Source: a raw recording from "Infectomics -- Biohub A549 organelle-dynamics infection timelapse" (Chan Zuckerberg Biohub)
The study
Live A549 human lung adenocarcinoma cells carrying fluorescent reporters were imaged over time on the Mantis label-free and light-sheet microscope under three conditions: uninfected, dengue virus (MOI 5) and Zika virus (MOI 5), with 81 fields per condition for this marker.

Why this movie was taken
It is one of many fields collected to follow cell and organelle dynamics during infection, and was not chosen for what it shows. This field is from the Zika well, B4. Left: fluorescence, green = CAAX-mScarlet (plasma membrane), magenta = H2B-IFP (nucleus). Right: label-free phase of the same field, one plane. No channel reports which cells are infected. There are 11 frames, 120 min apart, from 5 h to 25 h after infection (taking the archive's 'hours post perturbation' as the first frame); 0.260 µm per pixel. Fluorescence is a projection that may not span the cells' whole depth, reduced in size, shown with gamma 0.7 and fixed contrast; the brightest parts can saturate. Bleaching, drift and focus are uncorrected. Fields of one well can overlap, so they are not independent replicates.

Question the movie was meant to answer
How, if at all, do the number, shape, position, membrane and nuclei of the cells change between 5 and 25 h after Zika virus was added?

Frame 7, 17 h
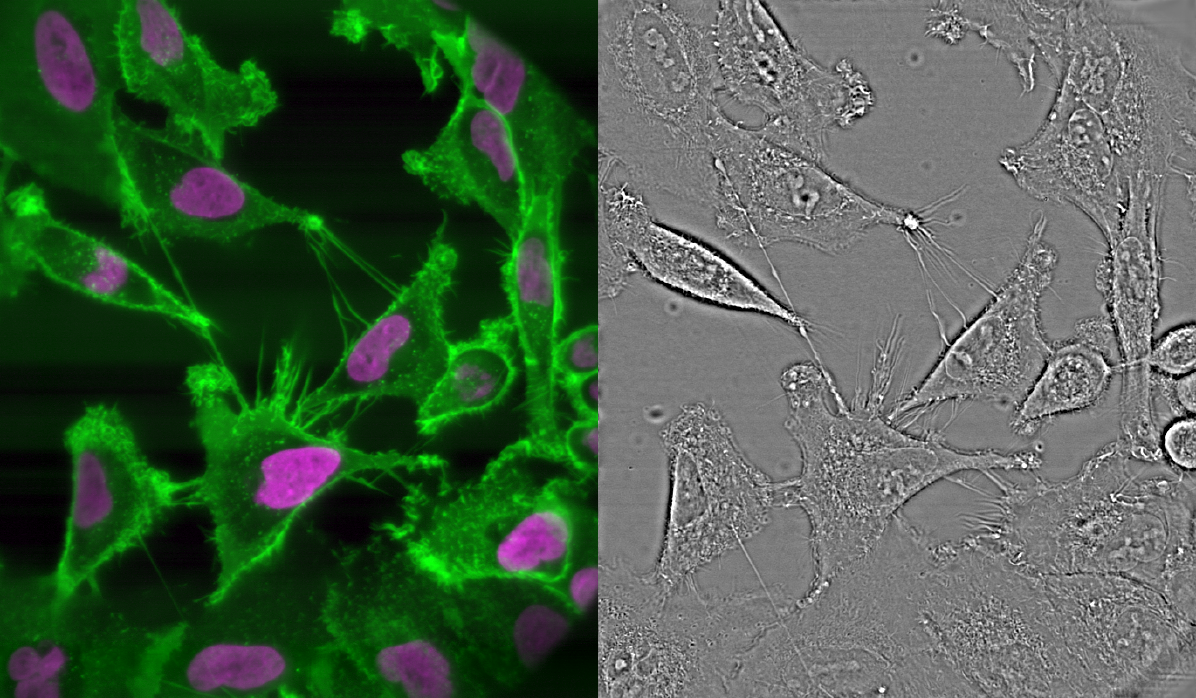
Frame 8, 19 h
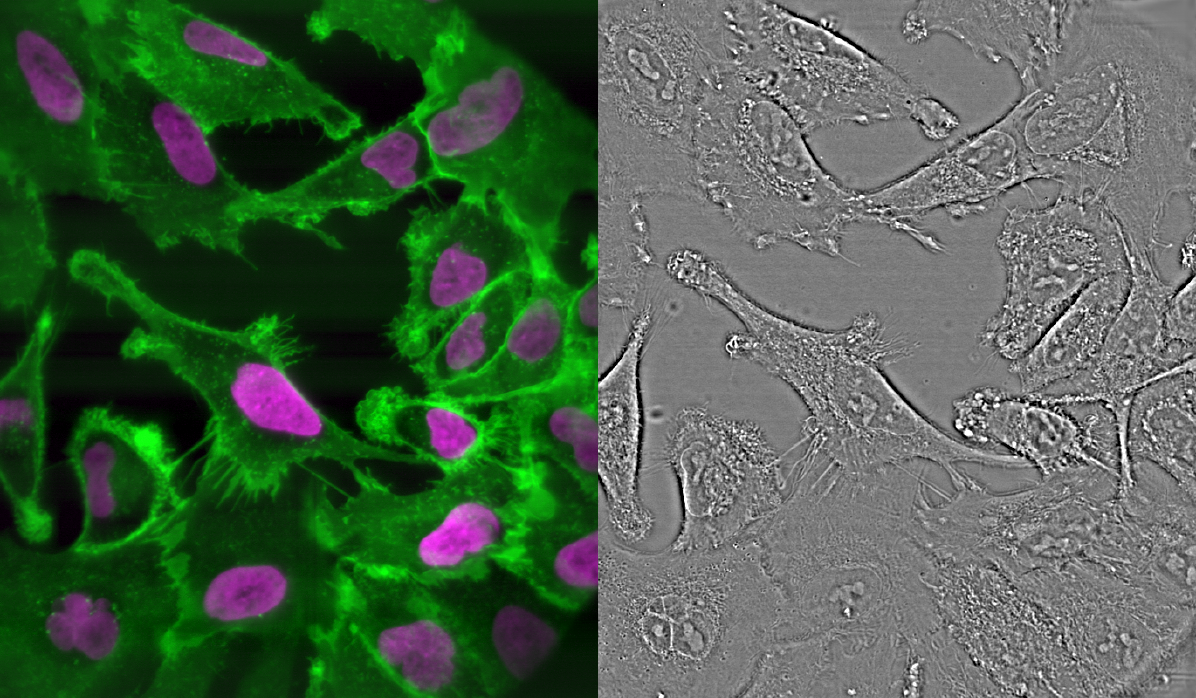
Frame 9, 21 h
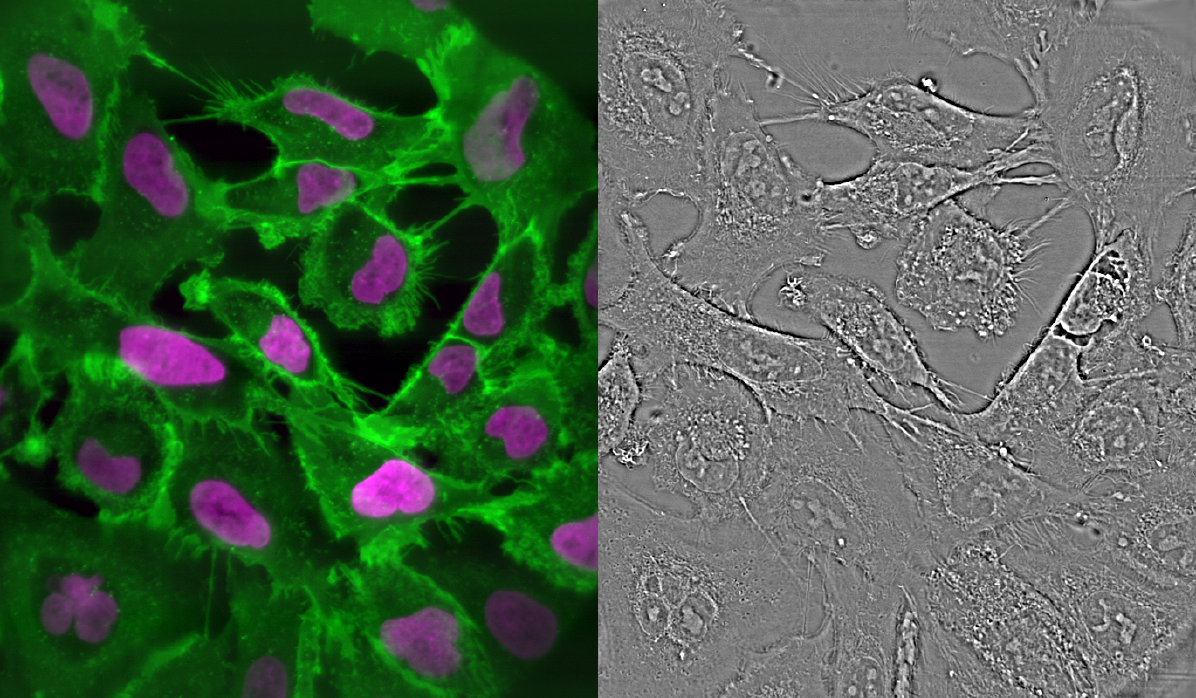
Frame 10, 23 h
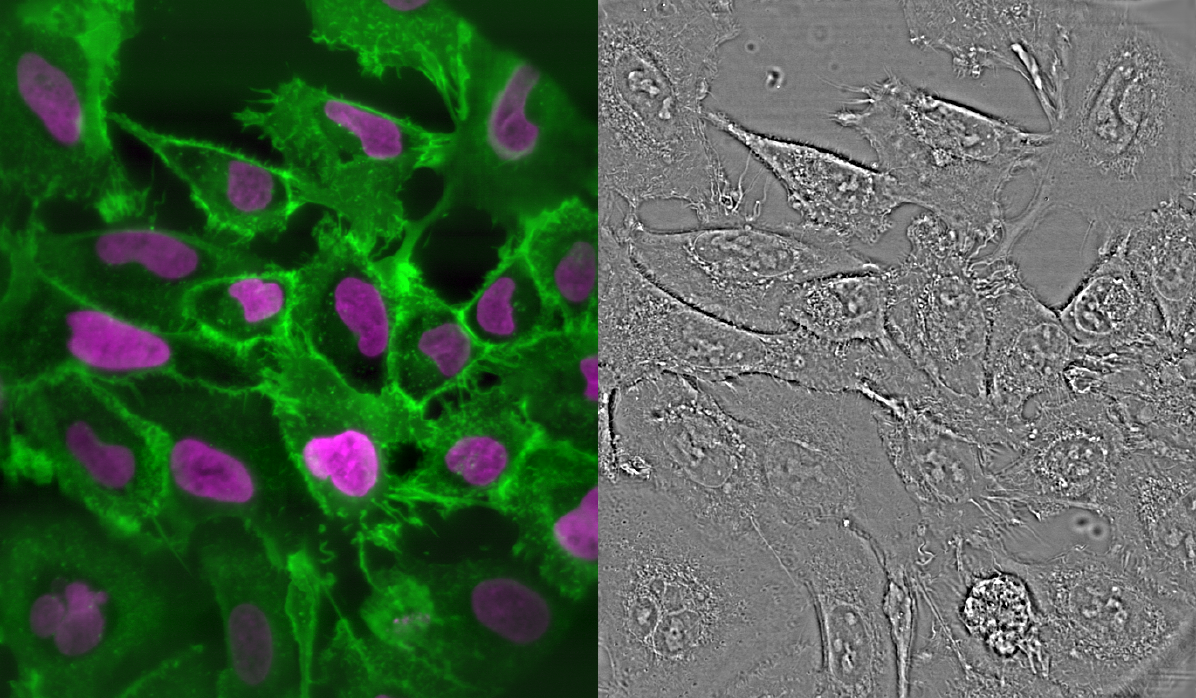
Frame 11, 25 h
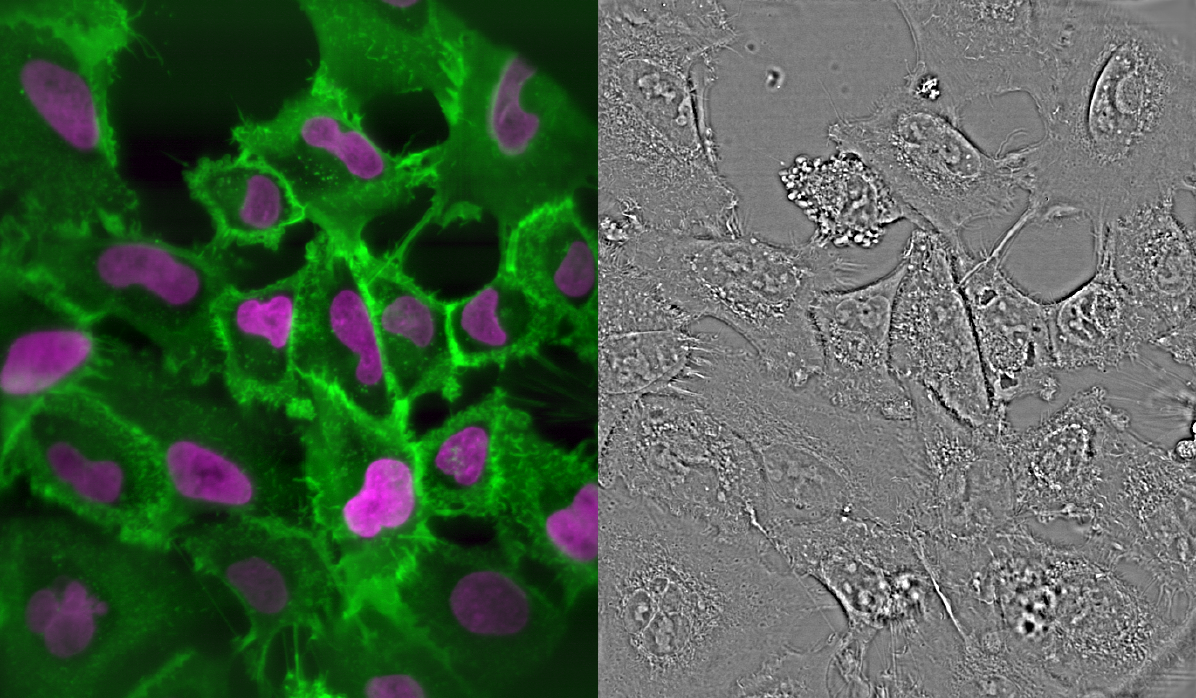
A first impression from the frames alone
Late indented nuclei are concentrated in small, packed cells, while most broad flat neighbours keep smooth oval nuclei. Seen: at 21-25 h most notched or bean-shaped H2B nuclei belong to small, tightly bounded cells in the central and right cluster. Most large flat cells at the left and bottom have ovals; the many-lobed nucleus at lower left is an exception. Earlier counts gave more indentation late in this well than in the uninfected fields. The patchiness gives two opposed readings. Infected cells could form a cluster with replication compartments pressing on their nuclei, or small and crowded cells could simply have less room. Recent division is a third option, because early-G1 nuclei can stay notched around the centrosome. The pattern may carry the clue to whether this is viral or a matter of density.

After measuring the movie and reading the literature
Late notched nuclei: not clearly a crowding effect
In this one Zika-well field 11 of 17 nuclei were notched or lobed at 25 h, without a detectable concentration in small packed cells (6 of 8 small, 5 of 9 large); all 7 single-notched nuclei in fully visible cells were dented on the roomier side of the cell, which fits something inside the cell pressing on the nucleus, but whether that is virus was not tested.

The deciding test, a viral stain mapped onto notched nuclei, is not possible in this dataset, so the cause stays open.

The first reader saw notched nuclei concentrated in small, packed cells late in a Zika-well field. Late notching is there: low-solidity nuclei rise from 1 of 10 at 15 h to 9 of 17 at 25 h, and partly masked visual scoring finds 11 of 17 notched or lobed. The concentration is not detected. Small cells have 6 of 8, larger cells 5 of 9, the central-right cluster 5 of 7 and elsewhere 6 of 10. Conspicuous notches also sit in broad cells. Seventeen cells cannot exclude a modest link, and across all six fields, uninfected cells included, smaller cells and nuclei do have slightly less convex nuclei (rho 0.27 and 0.42). That tendency needs no virus.

Uninfected nuclei are often irregular too, 18 of 47 against 29 of 44 in the Zika well. The difference fades to 17 of 30 against 18 of 47 (p=0.16) without one Zika field that was irregular from 5 h. With one well per condition, a viral effect on frequency is not established.

Direction is the more useful clue. Squeezing predicts a dent against the near border. In fully visible single-notched cells at 25 h, the dent faces the longer cytoplasmic side in 12 of 13 Zika-well cells (7 of 7 here) and 4 of 10 uninfected cells; smooth nuclei show no such difference (5 of 9 and 8 of 16). Phase shows a granular mass in several dents. But this test was exploratory. It is not significant at 21 or 23 h alone, a second direction measure barely differs (10 of 13 against 6 of 10), notch depth is similar, and phase texture is only a trend. An internal mass is favoured over crowding in this movie; a viral compartment, a centrosome-centred cluster after division and cell-line heterogeneity remain possible.

A projection loses depth, so overlap or tilt could create or hide some notches. Most here persist over two or three frames with sound contours, but the upper-right C-shape is less secure.

The record has no paper. The effect it would illustrate is published: Zika-infected SNB19 cells typically have bean-shaped nuclei beside the viroplasm at 24 h, and Zika replication vesicles gather on one side of the nucleus in A549. What remains new is small: no detectable packing effect in this field, and a notch-direction difference that needs replicate wells and a stain.

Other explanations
Cell-line and field heterogeneity, about 35% that it explains most of the condition difference: uninfected fields have 18/47 non-smooth nuclei, and the excess loses significance without 007003.
Small size or crowding, about 20% as an important cause: for, weak size-solidity correlation across six fields and in uninfected cells. Against, no detectable size or spacing link in main, spacing rho 0.07 across fields (p=0.49), and 7/7 main notches face the roomier side.
Post-mitotic notch around the centrosome, about 20%: also predicts inward notches. Rounded and small paired cells are seen at 15-19 h. Against only weakly: uninfected notches face inward in 4/10. Time since division not tested.
Projection or segmentation artefact, about 10% for the main pattern: the fluorescence is a projection that may miss depth, so tilted, overlapping or out-of-focus nuclei can look notched or smooth, and true contact with organelles or neighbours above or below is lost. The C-shaped upper-right nucleus overlies another outline at 21 h. Most other main notches persist over 2-3 frames with sound contours. Gamma and saturation can shift contours slightly. Two-hour sampling and a cropped field limit lineage and true cell area. Rivals may coexist, so these do not sum to 100%.

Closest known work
PMC8699624, opened (passages only): Zika in SNB19 astrocytoma cells; by 24 h 79% of infected cells have a mature viroplasm, and the nucleus is typically distorted into a concave 'bean-like' shape next to it (text cites Fig. 1a-e,h, not viewed). Same: virus, time, shape, dent beside a perinuclear mass. Differs: fixed and antigen-stained, another cell line; no cell-size or packing analysis in passages read. Left as new: only the weak null on packing and the exploratory notch-direction comparison in live A549.
PMC13288479, opened (passages): A549, Zika and West Nile replication vesicles gather on one side of the nucleus at the MTOC; indentation not reported in passages read.
PMC10754076, opened (passages): live imaging of flavivirus perinuclear replication compartments, 50-300 µm2; no indentation in passages read.
PMC13517270, opened: NS3-driven compartment; no match for bean, distort, concave, indent.
PMC4350100, abstract only: nuclear lobulation after faulty telophase reassembly.

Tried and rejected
Unscreened solidity was rejected as the main score because touching and mitotic nuclei mimic indentation. Small-cell concentration tested by area split, region split, whole-cell split, four-frame correlation, nuclear area and spacing: not detected in main, though a weak size correlation exists across fields. Not supportive of a viral mass: notch depth, centroid-direction measure, CAAX dimming; phase texture only a trend. Ten literature searches used. A check was an empty run and is not used. Dengue field and lineage history not examined.

